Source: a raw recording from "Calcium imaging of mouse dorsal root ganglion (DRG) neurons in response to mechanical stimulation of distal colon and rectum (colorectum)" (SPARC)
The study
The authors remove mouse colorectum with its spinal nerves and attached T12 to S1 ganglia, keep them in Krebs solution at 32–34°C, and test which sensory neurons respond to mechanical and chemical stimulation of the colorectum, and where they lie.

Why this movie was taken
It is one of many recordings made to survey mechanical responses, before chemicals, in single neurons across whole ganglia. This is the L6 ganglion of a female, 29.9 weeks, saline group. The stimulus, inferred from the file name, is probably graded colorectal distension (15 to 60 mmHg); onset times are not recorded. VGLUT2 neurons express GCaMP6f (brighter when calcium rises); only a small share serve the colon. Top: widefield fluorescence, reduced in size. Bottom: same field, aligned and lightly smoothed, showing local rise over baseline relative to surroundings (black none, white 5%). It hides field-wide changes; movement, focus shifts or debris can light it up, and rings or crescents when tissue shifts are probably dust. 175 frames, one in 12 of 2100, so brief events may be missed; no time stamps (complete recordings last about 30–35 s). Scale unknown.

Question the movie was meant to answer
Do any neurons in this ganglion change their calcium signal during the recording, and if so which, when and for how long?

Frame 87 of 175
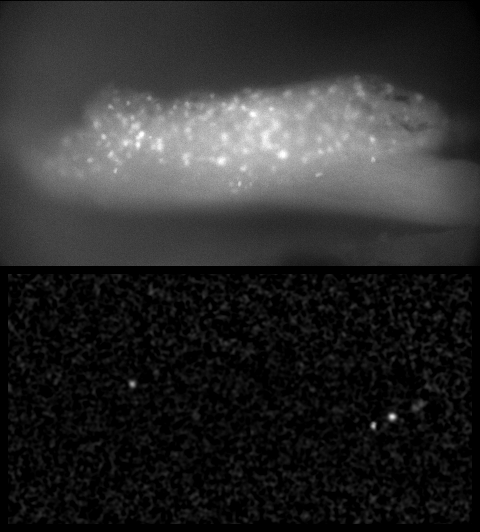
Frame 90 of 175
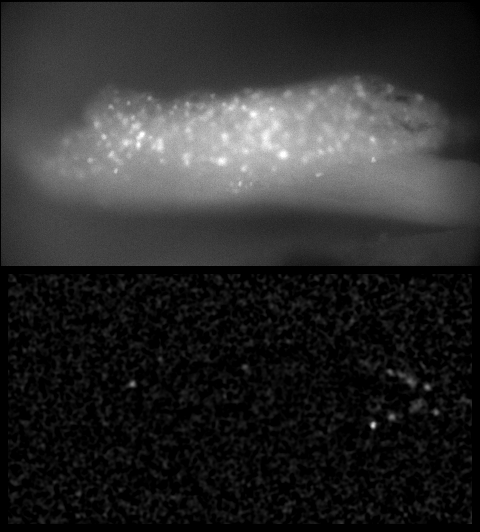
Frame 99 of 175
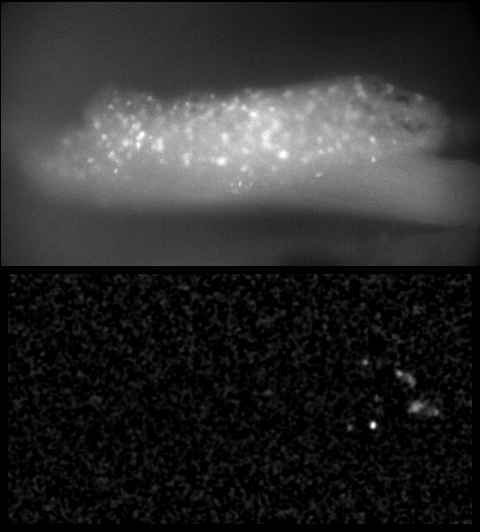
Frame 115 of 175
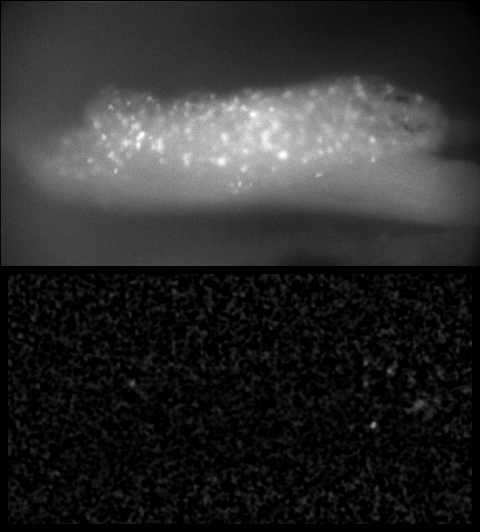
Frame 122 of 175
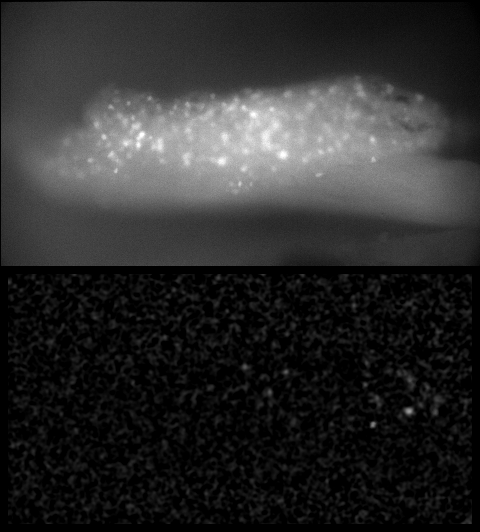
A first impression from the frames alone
A candidate OFF or unloading cell, active when its neighbours fall quiet. Frames: one fixed spot rises at 84-87 while the second shared episode fades, weakens at 90 as the neighbours return, and is absent through episodes three and four. It reappears by 155 after the fourth episode and lasts to 175. It is missing in the lulls near frames 51-56 and 115-120, so the pattern holds for two of four offsets. Established: typical distension afferents fire during stretch. Inference: the cell could respond to unloading or gut shortening, show rebound after stretch, or be spontaneous and coincide by chance. A reproducible OFF-type colorectal afferent would be unusual.

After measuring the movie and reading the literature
One neuron fires twice after gut stretch ends
In one mouse sensory ganglion, 1 of 23 active spots brightened in two of the four quiet periods after its stretch-driven neighbours dimmed; it skipped the other two and was not seen in a second recording of that ganglion, so chance firing explains it at least as well as a response to release.

What cannot be tested comes first. The file has no valve or pressure times, there is no repeat on the same focal plane, and no shear recording of this ganglion. So the observation can be checked, but not its cause.

Most colorectal sensory neurons fire while the gut is stretched. In this L6 ganglion many right-hand neurons brighten together from about frames 28, 57, 89 and 121 and dim at 49, 82, 114 and 147. If 175 frames span 35 s these are roughly 5-s steps, as in the lab's protocol; rising pressure is inferred.

One of 23 active spots behaves differently. It is flat before stimulation, rises to 5.6% at frames 87-88 after the second offset, decays by about 92 (overlapping the start of episode 3), then rises from about 150 and stays bright to the end. It does nothing at the first and third offsets.

Processing is unlikely to have made it. The unprocessed brightness shows both bouts with any ring, both are round and share a centre, and local gradients allow only about 0.5% from the largest shift. Keeping one frame in 12 could hide brief detail, but DRG transients last about 1.3 s, or 6 kept frames, so silence in the other gaps is probably real. Against this, 18% of the trace variance follows displacement.

Is it driven by unloading? For: it is the only spot above 1.5% in two quiet windows, and no bout starts during stretch. Against: two of four releases fail, including the presumed 45 mmHg one. Of nine other spots checked, four fire before any stimulus and four are strongly active in the final quiet period although they also fire during stretch. A circular-shift test gives p=0.027, or 0.12 without most of the tail; about 0.6 such matches are expected among 23 spots.

The same ganglion's second recording shows nothing there, but at another focal plane. Three other distension movies could not serve as a test: the detector returned 26, 8 and 16 hits, and the nine inspected looked like dipoles, edges or diffuse or noisy changes rather than cells. Movement can therefore imitate OFF cells in this dataset, though not with the round shape seen here.

I prefer stimulus-unlocked firing (about 55%). A true, unreliable unloading response (about 17%) and a flow-sensitive mucosal cell excited by drainage (about 12%) remain. The nearest paper opened, PMC6513768, describes mucosal cells silent to distension; no release-activated class appears in passages read. Only that possibility would be new, for one cell in one animal.

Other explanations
1. Unreliable OFF / unloading-sensitive colorectal afferent, about 17%. For: both bouts begin 0-5 frames after an offset, none starts in an episode. Against: 2 of 4, ungraded, 0 of 1 in Lyr2, late bout shared in time with 4 of 9 other spots. Untested: pressure alignment, repeats.
2. Mucosal (shear-sensitive) afferent excited by drainage flow, about 12%. For: the lab's mucosal class ignores distension and answers luminal flow (PMC7991386; PMC6513768). Against: filling also moves fluid yet evokes nothing; last bout exceeds 20 frames; two releases do nothing. Untested: no shear recording of this ganglion is listed.
3. Neuron serving another tissue (colorectal cells are under 10% of L6), active from cut or moved nerve, about 11%; it differs from the preferred account only in target. Untested: no tracer.
4. Delayed after-firing or gut contraction, about 3%. Against: no firing in stretch; the 2019 Krebs held nifedipine and indomethacin (not confirmed for this file).
5. Movement, focus or subtraction artefact, about 2%. For: such artefacts do imitate OFF responses in the other distension movies, and 18% of variance tracks shift. Against: round spot, low local gradient, silent in gaps 1 and 3.

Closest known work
Nearest: PMC6513768 (opened in part): same lab, 791 neurons in the same kind of preparation, four classes by response to distension or shear, about 32% mucosal and so silent to distension; Fig. 3B,C plot examples. No OFF class in passages read. What would be left as new is only a cell firing at release, which this movie does not establish.
PMC7991386 (opened): same preparation and steps; same four classes; no release response in text read.
PMC6288476 (opened, keyword passages): review of muscular, mucosal, muscular-mucosal, mesenteric, serosal types; mucosal cells silent at rest, brief bursts to stroking; mesenteric ones rapidly adapting. No release-only type in passages read.
PMC3791392 (opened, keyword passages): mouse rectal endings firing to stretch with muscle paralysed; no OFF in passages read.
PMC13254814 (opened, keyword passages): bladder afferent types by filling, drained after each stimulus; no emptying-activated unit in passages read.
Searches gave no direct precedent in titles and openings; absence there is weak evidence.

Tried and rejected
Background-subtraction artefact (four rings and raw brightness). Motion and focus. Weak hidden response in gaps 1 and 3: none in raw data. Lyr1 and Lyr2 as simultaneous cameras: jitter correlates 0.08-0.13 between them against at least 0.95 within a movie (maximum 0.23 at any lag to 10 frames), so probably separate trials. Lyr2 spot at (399,149) as the same cell: about 7 px away and ON-type. OFF scan of three other distension movies: 26, 8 and 16 hits; 9 inspected, none a convincing cell; the T12 hit at (184,113), raised in 4 of 4 windows, is a red-blue dipole at a gradient of 3%/px, as tissue shift gives. Their epoch times were read from panel rasters. Shifting the OFF windows in the main movie as a null was uninformative: shifted windows land on stimulus-driven episodes and find 1-12 spots. First registration attempt failed on a software argument.

